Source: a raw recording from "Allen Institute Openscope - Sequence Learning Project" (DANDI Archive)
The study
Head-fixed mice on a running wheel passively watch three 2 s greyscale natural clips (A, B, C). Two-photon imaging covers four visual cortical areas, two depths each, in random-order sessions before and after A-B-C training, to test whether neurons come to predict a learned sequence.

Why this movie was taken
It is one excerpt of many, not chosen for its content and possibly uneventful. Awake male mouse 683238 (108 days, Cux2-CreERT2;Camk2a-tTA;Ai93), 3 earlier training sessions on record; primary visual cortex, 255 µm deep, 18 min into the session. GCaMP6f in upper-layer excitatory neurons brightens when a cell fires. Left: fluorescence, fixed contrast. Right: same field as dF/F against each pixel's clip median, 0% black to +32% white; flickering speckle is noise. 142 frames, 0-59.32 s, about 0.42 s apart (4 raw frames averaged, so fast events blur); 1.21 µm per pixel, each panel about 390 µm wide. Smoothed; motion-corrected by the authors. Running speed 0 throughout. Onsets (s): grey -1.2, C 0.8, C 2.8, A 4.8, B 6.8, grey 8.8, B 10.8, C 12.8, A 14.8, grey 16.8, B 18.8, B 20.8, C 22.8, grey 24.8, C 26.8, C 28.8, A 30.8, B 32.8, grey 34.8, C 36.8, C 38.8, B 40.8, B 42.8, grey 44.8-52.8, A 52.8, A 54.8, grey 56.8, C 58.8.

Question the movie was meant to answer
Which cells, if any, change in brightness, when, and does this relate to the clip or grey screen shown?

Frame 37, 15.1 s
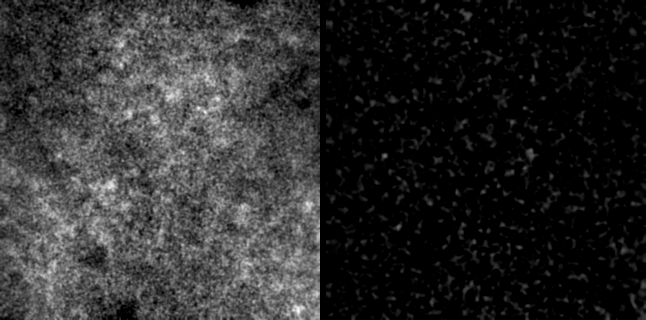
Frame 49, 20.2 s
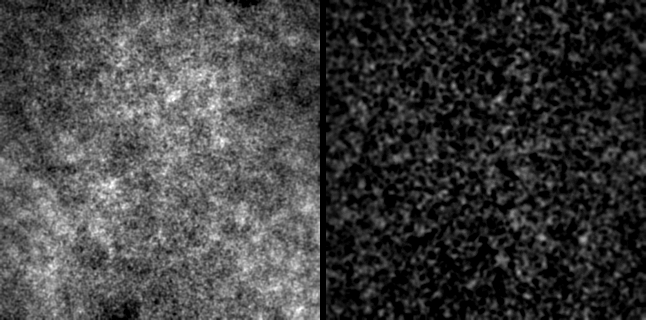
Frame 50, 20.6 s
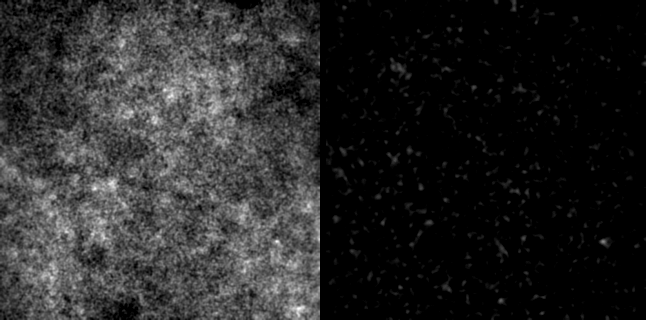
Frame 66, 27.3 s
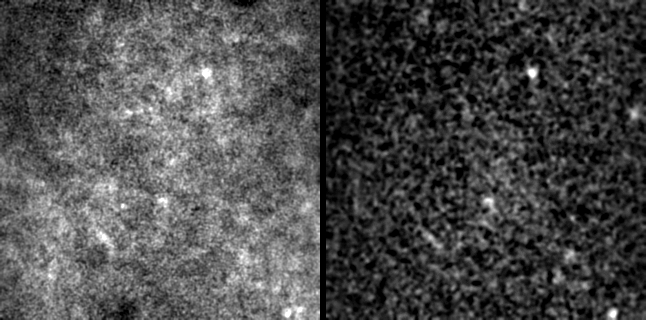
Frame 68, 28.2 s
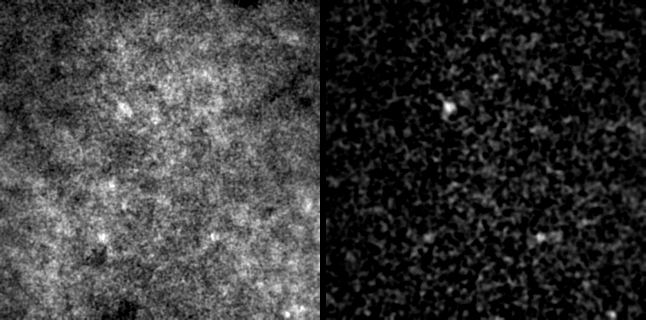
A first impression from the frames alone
The late-B neuron fires only when B follows A or B, not grey or C. Seen: clear late-B events occur in both A-to-B passes and both B-to-B passes, and none in two grey-to-B passes and one C-to-B pass. A-to-B is the trained order, but the B-to-B responses argue against a simple trained-transition code. Inference: recent context, adaptation state or eye position could gate a B feature response. The split was noticed after the fact in only seven trials, and weak firing could have been missed.

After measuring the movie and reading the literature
A patchy late-clip neuron, not a context rule
One mouse visual-cortex neuron fires only about 1.5 seconds into film clip B, strongly on 11 of 24 showings across three recordings over eight days, and the apparent rule that the preceding clip decides whether it fires fails in other recordings of the same cell.

Two needed tests could not be run: the full sessions with many B trials per predecessor, and pupil or eye position. The test that could be run, the same cell in other recordings, came out against the context rule.

The neuron and its timing are real. In the main movie its light rises 20-26% for one or two frames, 1.3-1.8 s into B, on four of seven B trials (8-10.5 robust SD), and never exceeds 2.2 outside late B. The field neither shifts nor loses focus on silent trials. One correction: B after grey at 18.8 s gives a weak bump of 3.7 SD at the usual phase, beyond the temporal and spatial nulls. The count is four strong, one weak, two absent.

Two recordings of this mouse, made eight and five days earlier, show the same tissue (local correlation 0.91 and 0.87). In the day-103 session the only one of 102 active spots that fires strongly only in late B sits 2 px from the mapped position. The cell's late-B timing therefore persists over eight days in three one-minute excerpts.

The rule does not. In the held-out random session the cell fired after C (9.8), failed after C once, fired after A (18.1) and failed after A (0.5). In training, where A always came first, 4 of 10 trials were strong. The same predecessor gives both outcomes. Over all movies, strong responses were 7/14 after A, 3/3 after B, 1/3 after C and 0/4 after grey. The first reader's split keeps p = 0.029 in the pooled random sessions, but the held-out session alone gives 0.49; with four hits, 3 of 35 patterns would look like some perfect split (inference).

A hint about grey remains: 0 of 4 against 11 of 20 after clips, p = 0.098, or 0.30 with a lower threshold. Loosely selected locked cells show no general grey penalty, 24/51 against 62/144, but 15 of 24 come from one movie. Three B-locked cells of the day-103 movie were all silent at 36.8 and 40.8 s, after A and after grey, which hints at shared state. I give a grey effect in this cell about 10%.

Could processing make this? Averaging four raw frames halves time resolution and may hide weak firing, so 'absent' means below threshold; frame phase overlaps for hits and misses, and background choice does not alter the random-session pattern. The one-minute excerpts are the main weakness: few trials make a false rule easy.

Known work covers the rest: V1 movie responses are brief, fixed in time and variable in gain (PMC8397750). Why single trials fail is untested.

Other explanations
1) Strict gate: contradicted by 2 of 7 trials in the held-out random session (C>B 9.8; A>B 0.5) and by 6 of 10 A>B training trials without a strong response. About 2%.
2) Learned A>B code: the cell fires strongly on 3 of 3 B>B and 1 of 3 C>B, and on 7 of 14 A>B. The needed comparison, the same cell in random order before training, was not available. About 2%.
3) Graded weakening after grey in this cell: for, 0 of 4 strong after grey; against, one of the four is weak rather than absent, p = 0.098-0.30. No general grey penalty in 24 loosely selected locked ROIs (24/51 after grey, 62/144 after clips); without this cell about 24/47 and 55/134 (arithmetic). 15 of the 24 come from one movie. Among the two other B-locked cells of the day-103 movie, strong responses after grey were 0 of 2 and 1 of 2, which decides nothing. About 11%.
4) Eye position, arousal or slow state: compatible, and a possible cause under the best explanation. All three B-locked cells in the day-103 movie were silent on the B trials at 36.8 s (after A) and 40.8 s (after grey), a hint of shared state, with 3 cells only. Running was 0; pupil and eye untestable.
5) Artefact of motion, focus, display or background: under 2%.
6) Wrong cell across days: about 3%.

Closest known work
Nearest: PMC8397750 (opened, passages): mouse V1 L2/3 responses to repeated natural movies are brief episodes (about 0.59 s), stable in time but variable in gain over trials and weeks. Same: fixed phase, variable amplitude over days. Different: GCaMP6s, no shuffled predecessor. Left as new: nothing general; only one more example cell, with a predecessor comparison too small to decide.
PMC9981605 (opened, passages): trial variability in V1 modelled by adaptation to preceding gratings plus expectation. Different: gratings.
PMC12803279 (opened, passages): local adaptation and global context in V1 oddball sequences. Different: gratings; stimulus-specific adaptation would predict weaker B>B, which was strong in 3 of 3 here.
PMC10849505 (opened, passages): ABCD grating training, cells classed by sequence context. Different: 250 ms gratings, cells not tracked across days.
PMC7018721 (abstract only): sparse, trial-variable V1 responses to natural images.

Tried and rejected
Motion or focus as the cause of misses. Temporal and spatial nulls for the weak grey>B event (it survives), but with a 3 px disc it falls to 2.4. Background contamination: ring mean, ring median, far ring, global and none give the same strong hits and misses in the two random sessions; in training two borderline trials (3.2 and 5.7) move across 4.5 with some choices. Frame-bin phase: first-frame offsets overlap for hits (1.19-1.50 s in main) and misses (1.27-1.40 s). Another cell with this split in the main movie: none, so a shared gate could not be tested there. Generic grey penalty: absent in a loose pool. The first motion check crashed and was rerun.

